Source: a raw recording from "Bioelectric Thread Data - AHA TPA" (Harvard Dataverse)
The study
The authors seed fibrin threads with human iPSC-derived cardiomyocytes (WTC-GCaMP6f line) and 5% human cardiac fibroblasts, meant to carry excitation between pieces of heart tissue. The deposit examines electrical and calcium properties under different fabrication conditions; RPMI/B27 culture here is inferred from file names.

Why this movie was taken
It is one of repeated trials on one thread, unpaced or paced at 0.5-2 Hz, so trials are not independent. This one is unpaced: no stimuli on the recorded trigger channel. Four panels show one field. Top: voltage-dye camera (di-4-ANEPPS), raw left, -dF/F (0-2%) right; motion and vibration dominate it, so it is not a reliable voltage readout. Bottom: GCaMP6f, raw left, dF/F (0-29.9%) right, bright = higher calcium; this camera was mirrored and is flipped to match. Channel identities are inferred from the signals. Change runs black-purple-orange-pale yellow against a running baseline (2 s top, 4 s bottom), lightly smoothed. The whole recording: 409 frames of 20 ms (averaged from 1 ms), 8.18 s; 60 µm per camera pixel, enlarged 2x. Motion is uncorrected, so edge flicker can be movement and nearby glow scattered light; use of a contraction blocker is not recorded.

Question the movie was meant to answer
Without pacing, does calcium in the thread change, and if so when, where and how regularly?

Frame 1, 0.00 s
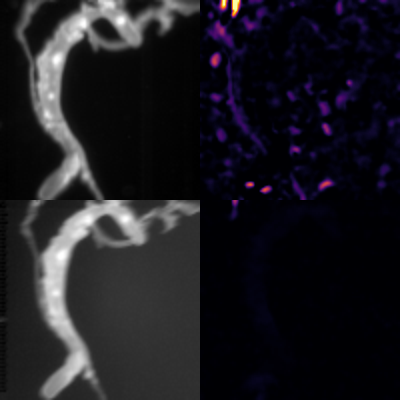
The tissue is a curved fibrin thread populated by human iPSC-derived cardiomyocytes with a few cardiac fibroblasts; a loop, a thin side strand and finer branches adjoin it. In cardiomyocytes generally, an action potential opens L-type calcium channels, and the entering calcium triggers further release from the sarcoplasmic reticulum. Cytosolic calcium rises, drives contraction, then falls as SERCA and Na⁺/Ca²⁺ exchange clear it. Gap junctions can carry excitation from cell to cell, and immature iPSC-derived cardiomyocytes often fire without a stimulus. With no pacing, the recording therefore tests whether the thread generates its own beats, and whether they are regular and shared along its length.

At this moment the thread appears to be at or near diastolic calcium: GCaMP6f dF/F is almost at baseline, with only a very faint glow along the main arc that could be the tail of an earlier transient or simply baseline offset. The bright raw thread reports indicator-bearing tissue, not high calcium by itself, since cell density and thickness also set its brightness. The one stronger calcium-channel signal, at the upper end of the side strand, is probably movement of its edge. The scattered voltage-channel patches, many off the tissue, do not show depolarisation. One frame cannot yet reveal automaticity.

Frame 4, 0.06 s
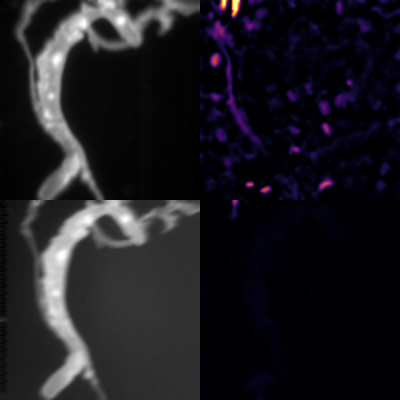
The thread stays quiet over these 60 ms. GCaMP6f dF/F remains close to baseline along the whole arc, and no segment begins the calcium rise that would mark a spontaneous beat. In iPSC-derived cardiomyocytes a transient usually lasts several hundred milliseconds, so this window is too short to say whether the faint glow on the arc is a slowly clearing tail of an earlier beat or only baseline offset. The steady calcium-channel signal at the upper end of the side strand has not spread into the thread, so it gives no sign of a propagating wave.

In the voltage channel, a thin line along the thread's outer border strengthens slightly while the one on the lower thin strand fades. With no matching calcium change and the signal confined to borders, this is probably a tiny tissue shift or vibration rather than depolarisation. The interval fits a diastolic pause but does not show whether the thread beats on its own.

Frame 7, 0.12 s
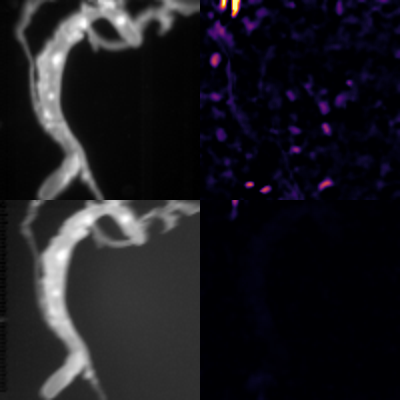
The thread remains in diastole: GCaMP6f dF/F stays almost at baseline along the whole arc, and no segment starts the rapid calcium rise that sarcoplasmic reticulum release would produce in a spontaneous beat. The faint glow on the arc neither brightens nor clearly fades, so residual calcium still being cleared and simple baseline offset both remain possible. The signal at the upper end of the side strand is also unchanged and still has not spread.

The thread probably shifted slightly sideways. In the voltage channel the line along its outer border fades over these 60 ms, while weak lines emerge along its inner border and the lower thin strand. Opposite changes on the two borders, with no matching signal across the cell-filled interior, fit a tiny displacement better than repolarisation, which strengthens the earlier reading of movement. Without a calcium rise, nothing here shows that contraction caused it; vibration or drift would suffice.

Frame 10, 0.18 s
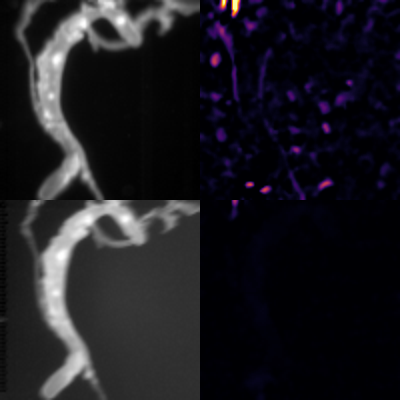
The thread stays in diastole: GCaMP6f dF/F remains almost at baseline along the whole arc, and no segment begins a calcium rise. The faint glow has not clearly declined since the start of the recording, which leans slightly toward baseline offset over a clearing transient, though 0.18 s is too short to exclude slow removal by SERCA and Na⁺/Ca²⁺ exchange.

The tissue probably continues to shift sideways toward the convex side of its curve. In the voltage channel, lines sharpen progressively along the thread's inner border, the matching edge of the lower thin strand, and the narrow seam where the side strand runs beside the thread, while the earlier line on that strand's outer face disappears. Because this signal marks lost fluorescence, darkening along edges that face the same way is what a small common displacement would produce; depolarisation should involve the cell-filled interior. With calcium flat, vibration or drift explains this better than contraction.

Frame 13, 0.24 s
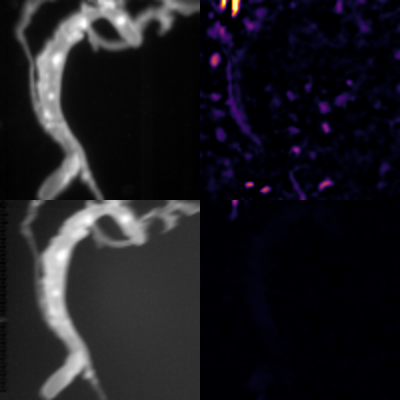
The thread remains in diastole. GCaMP6f dF/F stays almost at baseline along the whole arc, with no local calcium rise that could mark a pacemaking site or an arriving wave, and the signal at the upper end of the side strand has not spread.

The thread probably swings back toward its concave side. In the voltage channel, the inner-border line is nearly gone within 20-40 ms, while a line builds along the outer face of the side strand and continues down the thread's outer border. Borders alternating within about 0.2 s, without a calcium rise, suggest vibration more than contraction or steady drift; iPSC-derived cardiomyocytes usually beat more slowly. The lower thin strand keeps its line on the same face, so the earlier idea of one common displacement was too simple: the tissue probably flexes, with parts moving differently. The cell-filled interior still shows no coherent depolarisation.

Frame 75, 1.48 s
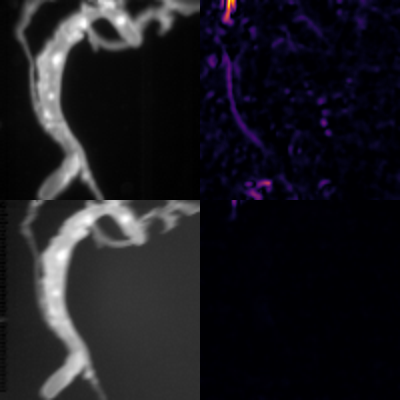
The thread is still in diastole and now sits closer to its calcium floor. No segment shows a calcium rise at any moment from 0.24 to 1.48 s, so no beat occurred in this interval. The faint GCaMP6f glow along the arc has almost gone, but it faded slowly and at a similar pace in most segments, with raw brightness falling only about 0.6% per second. A transient still being cleared by SERCA and Na⁺/Ca²⁺ exchange should fall faster and flatten, so indicator bleaching, exaggerated by the running baseline, is the likelier cause. A very slow decline in resting calcium remains possible.

The thread keeps swaying. Its voltage-channel line passes between outer and inner borders about three to four times a second, with displacements below 1 µm, while calcium stays flat. Rhythmic contraction at that rate should bring calcium transients, so vibration is now the stronger explanation. The side strand's upper-end signal persists without spreading, so it still reveals no pacemaking site.

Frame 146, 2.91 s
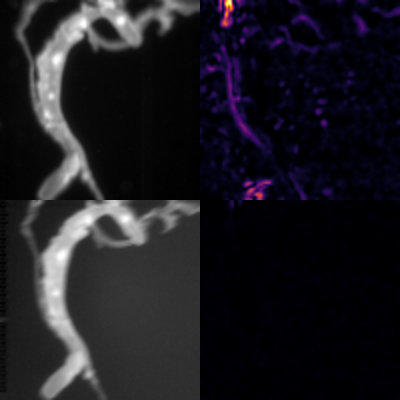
The thread remains in diastole, with its calcium at the floor. The last trace of GCaMP6f glow along the arc is gone, and no segment rises at any moment from 1.48 to 2.91 s, so no beat occurred in this interval. Resting calcium this flat suggests that SERCA and Na⁺/Ca²⁺ exchange hold it low and that no pacemaking cells are driving the thread here. Raw brightness still slips by a few tenths of a percent per second, a slow loss more typical of bleaching than of calcium clearance after a beat.

The upper end of the side strand has lost about half of its calcium-channel signal without any wave entering the thread. A slow settling of that edge, or the running baseline catching up, explains this better than a local calcium source.

The tissue still sways between outer and inner borders about four times a second, with displacements below 1 µm. Sustained motion over flat calcium strengthens the case for vibration over contraction.

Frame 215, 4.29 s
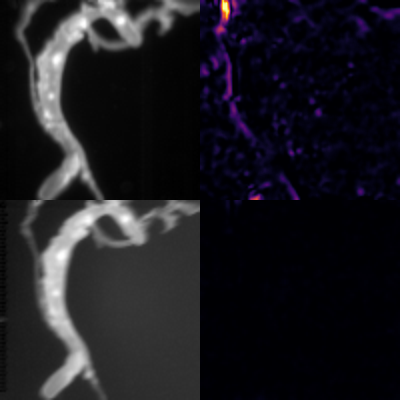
The thread is still at rest. GCaMP6f dF/F stays at the floor along the whole arc and lower segment from 2.91 to 4.29 s, and no frame in this interval contains a rise or a decaying tail. Raw GCaMP6f brightness along the arc slips by about 0.4-0.5%, continuing the slow loss that probably reflects bleaching, so there is no sign of resting calcium building up.

The whole recording so far is quiet, so any spontaneous beating must be slow or sparse. The cells' resting potential is probably stable enough that pacemaker-type currents do not bring them to threshold, but lost excitability would look the same; only paced trials, or a spontaneous beat, could separate these.

The sway continues, passing from outer border to inner border and back at close to 4 Hz. Its persistence over flat calcium again fits vibration rather than contraction, and the cell-filled interior shows no coherent depolarisation.

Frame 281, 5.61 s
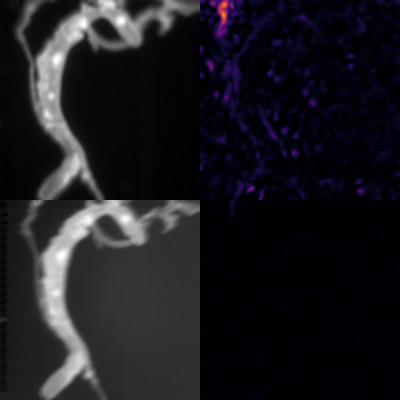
The thread remains at rest: GCaMP6f dF/F stays at the floor along the arc and lower segment from 4.29 to 5.61 s, with no local rise and no decaying tail in any frame. Because a running baseline could hide a slow change in resting calcium, the raw GCaMP6f signal is the better guide; along the arc it keeps slipping by about 0.3% per second, so the cells are not visibly loading calcium. More than 5.6 s without a beat makes frequent, regular beating on this timescale untenable, though a slow pacemaker remains possible.

The tissue moves less toward the end of this interval. Its voltage-channel border lines are weaker than at 4.29 s, and after the outer line fades by about 5.41 s, a short inner-border line persists to 5.61 s instead of alternating cleanly. Motion that varies in strength while calcium stays flat fits a waxing and waning vibration better than contraction. The cell-filled interior still shows no coherent depolarisation.

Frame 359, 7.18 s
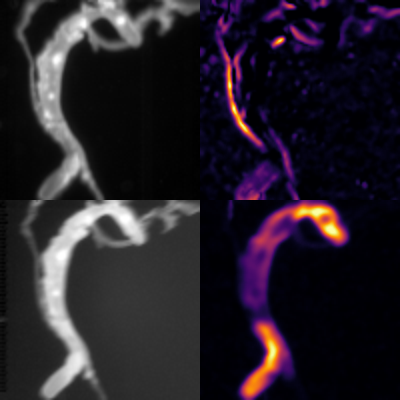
The thread fires a large spontaneous beat, so the quiet cells had not lost excitability. GCaMP6f brightens first in the middle arc at about 6.44 s, and the rise spreads both ways from there. Half-peak is reached at 6.53 s in the middle arc and at 6.83 s at the loop end almost 4 mm away, a slow wave of roughly 13 mm/s. Probably a small group of cells reached threshold and gap junctions passed the excitation on; iPSC-derived cardiomyocyte transients need both L-type entry and sarcoplasmic reticulum release (PMC3069979).

The lower segment waits. Cells just above the dim neck reach half-peak at about 6.58 s, those just below it only at 6.95 s, after which calcium runs down to the segment's end by 7.09 s. Few excitable cells, weak coupling or a current-to-load mismatch at the neck could cause this 0.37 s delay; a separate focus just below it could look the same. By 7.18 s the middle arc is already recovering while the loop end is near peak and the lower segment still climbs.

In the middle arc's interior the voltage dye dims by about 0.5% from 6.4 s, before clear displacement at about 6.6 s, and dimming reaches the loop and lower segment in the same order, about 0.1 s ahead of half-peak calcium. This is probably depolarisation, though motion can contaminate it. The tissue then shifts by up to about 3 µm, consistent with contraction. Border lines before 6.4 s come mainly from the running baseline, because raw tissue had not moved beyond its usual sway.

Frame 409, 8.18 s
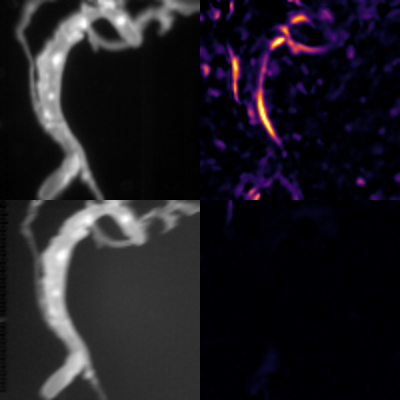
The thread recovers from its spontaneous beat. The far end of the lower segment, the last part excited, peaks at about 7.32 s, and calcium then falls everywhere; by 7.94 s GCaMP6f dF/F is near baseline and raw brightness has dropped too, so cytosolic calcium has really fallen. SERCA and Na⁺/Ca²⁺ exchange probably cleared most of it within about 0.8 s. The last traces lie in the loop end and lower segment and fade further by 8.18 s. Each region stays above half-peak for about 0.5-0.6 s, so the middle arc recovers first mainly because it fired first.

The thread relaxes as well. The tissue swings back from its displaced position to within about 1 µm of rest, oscillating at about 4 Hz as it settles. This is close to the sway seen before the beat, which may therefore be the thread's own mechanical ringing. The persistent inner-border line is exaggerated by a running baseline shifted during contraction.

The faint glow at 0.00 s does not match this tail: it was spread along the thread and faded over more than a second, whereas calcium here drops by two-thirds about every 0.25 s. It gives little support for an earlier beat. With one event in 8.18 s, the unpaced thread shows excitability, probable automaticity and a first site in the middle arc, but not regularity.

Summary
The thread is an excitable tissue. In iPSC-derived cardiomyocytes, calcium entering through L-type channels and sarcoplasmic reticulum release together make the transient (PMC3069979), and gap junctions can pass excitation onward. For the first 6.4 s the cells rested: no part of the imaged thread showed a calcium rise. A faint GCaMP6f glow at 0.00 s faded slowly, probably through bleaching and the running baseline.

Unpaced, calcium then rose first in the middle arc at about 6.44 s and spread both ways. Half-peak was reached at 6.53 s in the middle arc and 6.83 s at the loop end, roughly 13 mm/s. Below the dim neck it came only at 6.95 s, about 0.37 s after the cells just above, then ran to the segment's end by 7.09 s. Each region stayed above half-peak for about 0.5–0.6 s, and by 7.94 s SERCA and Na⁺/Ca²⁺ exchange had probably cleared most of the calcium. Voltage-dye dimming travelled in the same order about 0.1 s ahead of half-peak calcium, probably reporting depolarisation. Tissue shifts of up to about 3 µm followed in the arc, consistent with contraction. The earlier border signals reflect a sub-micrometre sway near 4 Hz.

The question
Answered for when and where; not for regularity. Yes, calcium changes without pacing: one large beat began at about 6.44 s in the middle arc, reached the loop and then, late, the lower segment, and had nearly cleared by 7.94–8.18 s. The raw GCaMP6f signal rose and fell with it, which supports a real calcium change. No other event occurred in the imaged thread, so any interval before this beat exceeded 6.4 s. One event cannot show regularity. The first visible rise marks the likely initiation site, but surface imaging at 20 ms cannot identify pacemaker cells.

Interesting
1. Conduction at the neck is delayed but not fixed. The crossing took about 0.37 s here, about 0.12 s in another unpaced recording of this thread, and under 0.1 s when paced at 1.6 Hz. A permanent shortage of cells therefore cannot explain it alone; marginal coupling, or mismatch between a weak source and its load, could. In iPSC-derived cardiomyocyte sheets, narrow-to-wide transitions cause delay or block under fast pacing (PMC6610482). A second focus below the neck is an alternative. Sure of the delay, unsure of the cause. Test: map at 1 ms with contraction blocked, pace from each end, then stain connexin-43 and troponin.

2. The pacemaker is slow and its site may shift. Each of four 8.18 s unpaced recordings of this thread holds one beat, starting in the middle arc here and nearer or at the neck in the others. Automaticity in these cells is thought to combine membrane and calcium clocks (PMC13466060). Moderate confidence in slow beating, low in any fixed interval. Test: record unpaced for minutes with a fixed baseline, then apply ivabradine or ryanodine.

3. The voltage channel may hold a real signal. Interior dimming of about 0.3–0.6% in most segments precedes half-peak calcium here and in the other unpaced beats, and in the middle arc it precedes clear motion. Moderate confidence for timing of excitation, none for repolarisation. Test: ratiometric di-4-ANEPPS imaging, which attenuates motion artefacts (PMC10952556), with contraction blocked.

